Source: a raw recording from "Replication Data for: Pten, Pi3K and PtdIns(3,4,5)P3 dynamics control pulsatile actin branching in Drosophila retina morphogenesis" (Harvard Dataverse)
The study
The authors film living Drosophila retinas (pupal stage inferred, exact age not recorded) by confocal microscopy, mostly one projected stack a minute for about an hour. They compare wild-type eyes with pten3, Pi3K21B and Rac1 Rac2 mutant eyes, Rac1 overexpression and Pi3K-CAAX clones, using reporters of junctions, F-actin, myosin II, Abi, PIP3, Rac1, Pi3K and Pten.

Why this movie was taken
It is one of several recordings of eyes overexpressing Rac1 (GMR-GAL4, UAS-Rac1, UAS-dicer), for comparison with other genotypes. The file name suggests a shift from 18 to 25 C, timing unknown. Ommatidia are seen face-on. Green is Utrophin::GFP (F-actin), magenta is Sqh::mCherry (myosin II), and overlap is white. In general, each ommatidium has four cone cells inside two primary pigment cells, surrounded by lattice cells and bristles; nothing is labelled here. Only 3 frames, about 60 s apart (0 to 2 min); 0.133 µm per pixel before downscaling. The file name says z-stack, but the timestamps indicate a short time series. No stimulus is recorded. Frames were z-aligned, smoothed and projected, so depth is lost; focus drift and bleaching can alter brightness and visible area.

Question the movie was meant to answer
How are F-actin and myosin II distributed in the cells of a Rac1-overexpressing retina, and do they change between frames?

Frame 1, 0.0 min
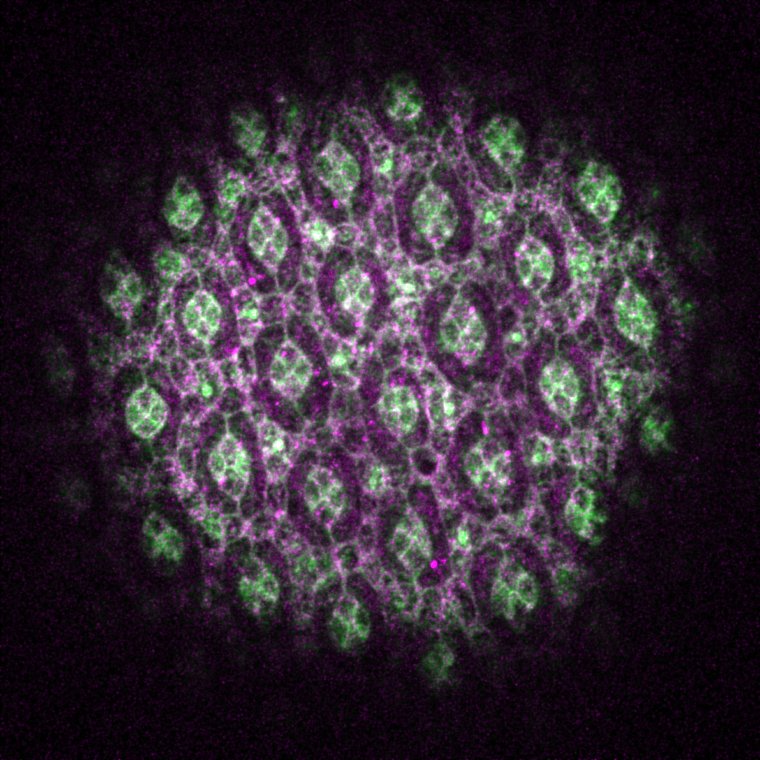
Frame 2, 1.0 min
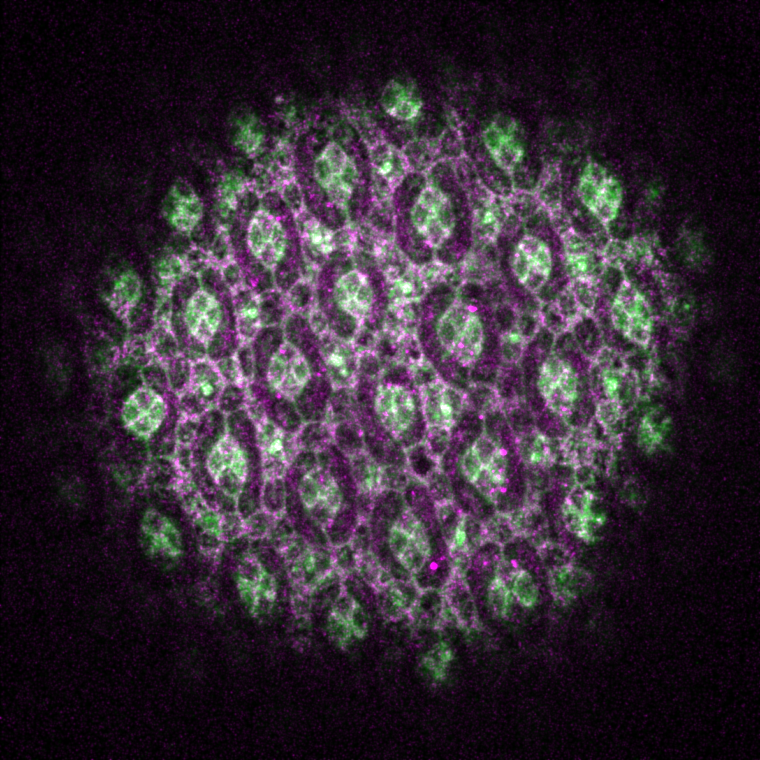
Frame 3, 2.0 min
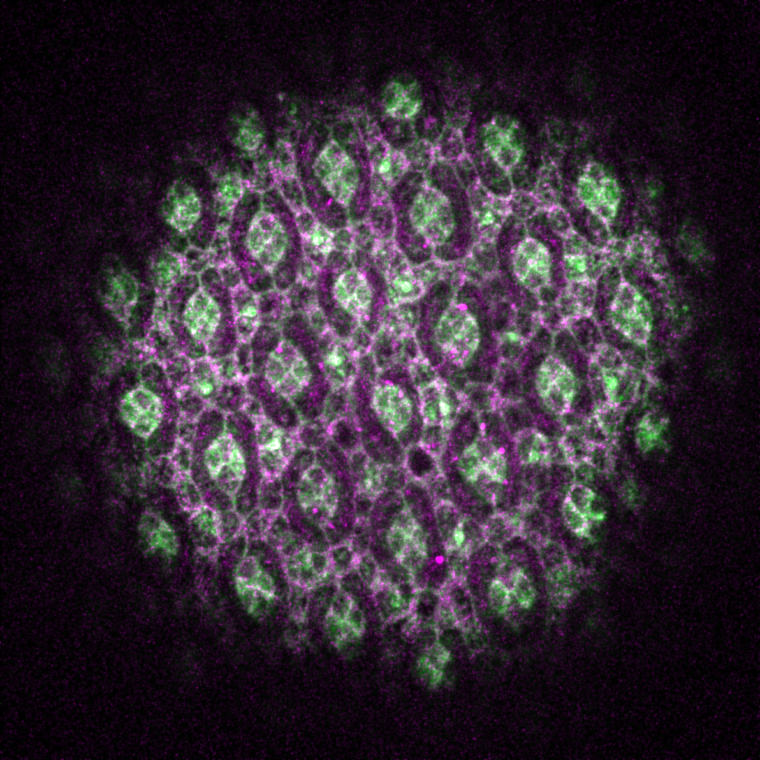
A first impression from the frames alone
Bristle-like F-actin spots keep an almost perfect one-per-ommatidium register although the lattice around them is disordered. Seen: nearly every cone cluster has one compact Utrophin-rich spot on the same side, at a similar distance (roughly half an ommatidial spacing). Each spot lies near the point where three ommatidia meet. The opposite three-fold point beside the same cluster usually lacks a spot. This holds in all frames. Known: in wild-type eyes, bristle groups and tertiary pigment cells take alternate vertices. Inference: if the spots are bristle groups, their placement is intact, and only the packing of the ordinary lattice cells between them is crowded. This qualifies the summary, which lists even bristle spacing only for wild type. It could mean that extra Rac1 (or a young age) affects lattice intercalation or pruning but not the earlier bristle pattern.

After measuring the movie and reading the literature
Bristle-like spots alternate normally with extra Rac1
In one fly eye making extra Rac1, bright actin spots that look like bristle cells sit at 19 of 20 of every second meeting point between eye units and at none of the 20 others, the same pattern as in wild-type eyes.

Two parts of the claim could not be tested: no marker identifies the spots as bristles, and without age-matched wild type or lattice-cell counts the disordered lattice cannot be blamed on Rac1.

What is seen is clear. In a normal fly retina, the points where three ommatidia meet alternate between a bristle group and a tertiary pigment cell. In this Rac1-overexpressing eye, compact actin spots occupy 19 of 20 points of one class and 0 of 20 of the other, in all three frames. Without triangulation, 15 of 17 interior clusters have a spot at one common vector and 1 of 17 at the opposite; random placements never exceeded 11. Each cluster has spots in three directions, shared with neighbours, so 'one on the same side' is a part of the usual alternate-vertex pattern.

Wild type shows it too: 23/23 against 0/24, and 23/25 against 2/25. Spots persist: over 31 frames in five movies, 88 of 99 stay above threshold in at least 90% of frames, against 1 of 97 points of the other class. Stable spots at fixed vertices fit bristle groups far better than actin pulses; identity remains an inference.

Several results limit 'intact' placement. Rac1 movie 2 scores 20/31 against 5/30, its spots scatter more than in either wild type, and at least one spot lies at the wrong class of vertex. The main eye is looser than wild type movie 4, though not than movie 1. Pi3K21B is also loose (23/33 against 6/31) and does not beat the random maximum in the second test (28 against 29). Nearest-neighbour spacing of thresholded spots was irregular because bright junctions were included. Stretch, focus or age could explain some of this; so could a mild genetic effect.

Lattice crowding and odd pigment-cell pairs are visible by eye, but ommatidial spacing is as regular as in wild type movie 1, which also has multi-cell gaps.

Projection, smoothing and downscaling lose depth and can shift or merge spots, or hide dim ones at the curved edge. They could add scatter and misses, but would not create spots at alternate vertices. A three-frame excerpt limits timing, not position. It is one eye.

The nearest opened paper, PMC2737617, already describes the three bristle niches and scores bristle and lattice errors separately. What is left as new is that one live Rac1 eye keeps the alternation. The record does not mention this and the source paper was not accessible. This is known anatomy, confirmed by measurement.

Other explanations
Rivals 1 and 2 concern the lattice, 3 to 5 the spots. (1) The crowded lattice is a young stage, not a Rac1 effect. For: several cell layers precede single file; wild type movie 1 has some multi-cell gaps and equal spacing CV. Against: irregular pigment-cell pairs in main, by eye only. About 45%. (2) Rac1 disorders lattice cells (with or without an effect on bristles). For: those irregular pairs; Rac signalling is reported to matter for lattice remodelling (cited). Against: no counts, no age match. About 50%; may coexist with 1. (3) Spots are transient actin pulses of ordinary lattice cells. Against: same vertices in 3 of 3 main frames; A spots persist through at least 90% of 31 frames in 88 of 99 across five movies. For: 3 of 19 main spots dip below a fixed threshold. About 3%. (4) Projection, normalisation or chance. Against: p=0.0003; 15/17 vs random maximum 11/17. About 1% for the alternation; a larger chance that projection or focus explains part of the offsets and misses. (5) Rac1 slightly loosens bristle placement. For: scatter in Rac1 movie 2 exceeds both wild types; main exceeds wild type 4. Against: main and Rac1 movie 1 overlap wild type 1; Pi3K21B is as loose as Rac1 movie 2, so stretch, age or focus could do it. About 35%.

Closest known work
Nearest: PMC2737617 (opened): three bristle groups at set vertices round each wild-type pupal ommatidium, rarely wrong at the centre of the eye; bristle errors and lattice-cell errors scored separately, with GMR-driven cindr knockdown as example. Same: the pattern and separate scoring. Differs: fixed tissue, junction stain, not Rac1. Left as new: only that one live Rac1-overexpressing eye keeps the alternation. PMC10690107 (passages opened): bristle complexes in every other vertex; cites Bruinsma 2007 and Del Signore 2018 for Rac signalling and myosin II in lattice-cell shape and remodelling (those not opened). Differs: formin mutants. PMC1950886 (passages opened): bristles and tertiary cells alternate; echinus mutants have extra, poorly sorted lattice cells. Differs: gene, no test of bristle register. PMC2895643 (passages opened): bristles alternate with tertiary cells and are non-essential for patterning; counts lattice cells only in ommatidia with three correctly placed bristle groups. Differs: no Rac1. PMC2885982 (search abstract only): sporadic bristle loss without miR-263a/b.

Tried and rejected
First two cluster detectors mixed spots with cone clusters; replaced by a bright-centre dark-ring detector with manual exclusions and a few manual additions in two movies. A first triangulation handled stretched lattices and missing clusters poorly; repeated after affine correction. Rac1 movie 2 stayed low and was checked by overlay. Spot-spot nearest-neighbour distance (median 0.44 and CV 0.62 in main) did not show regular spacing, because the threshold also picks bright lattice junctions and split spots; it is not used as evidence for regularity. Lattice-cell counts were not attempted. One search was refused by quota. The pten3 movie was not opened.

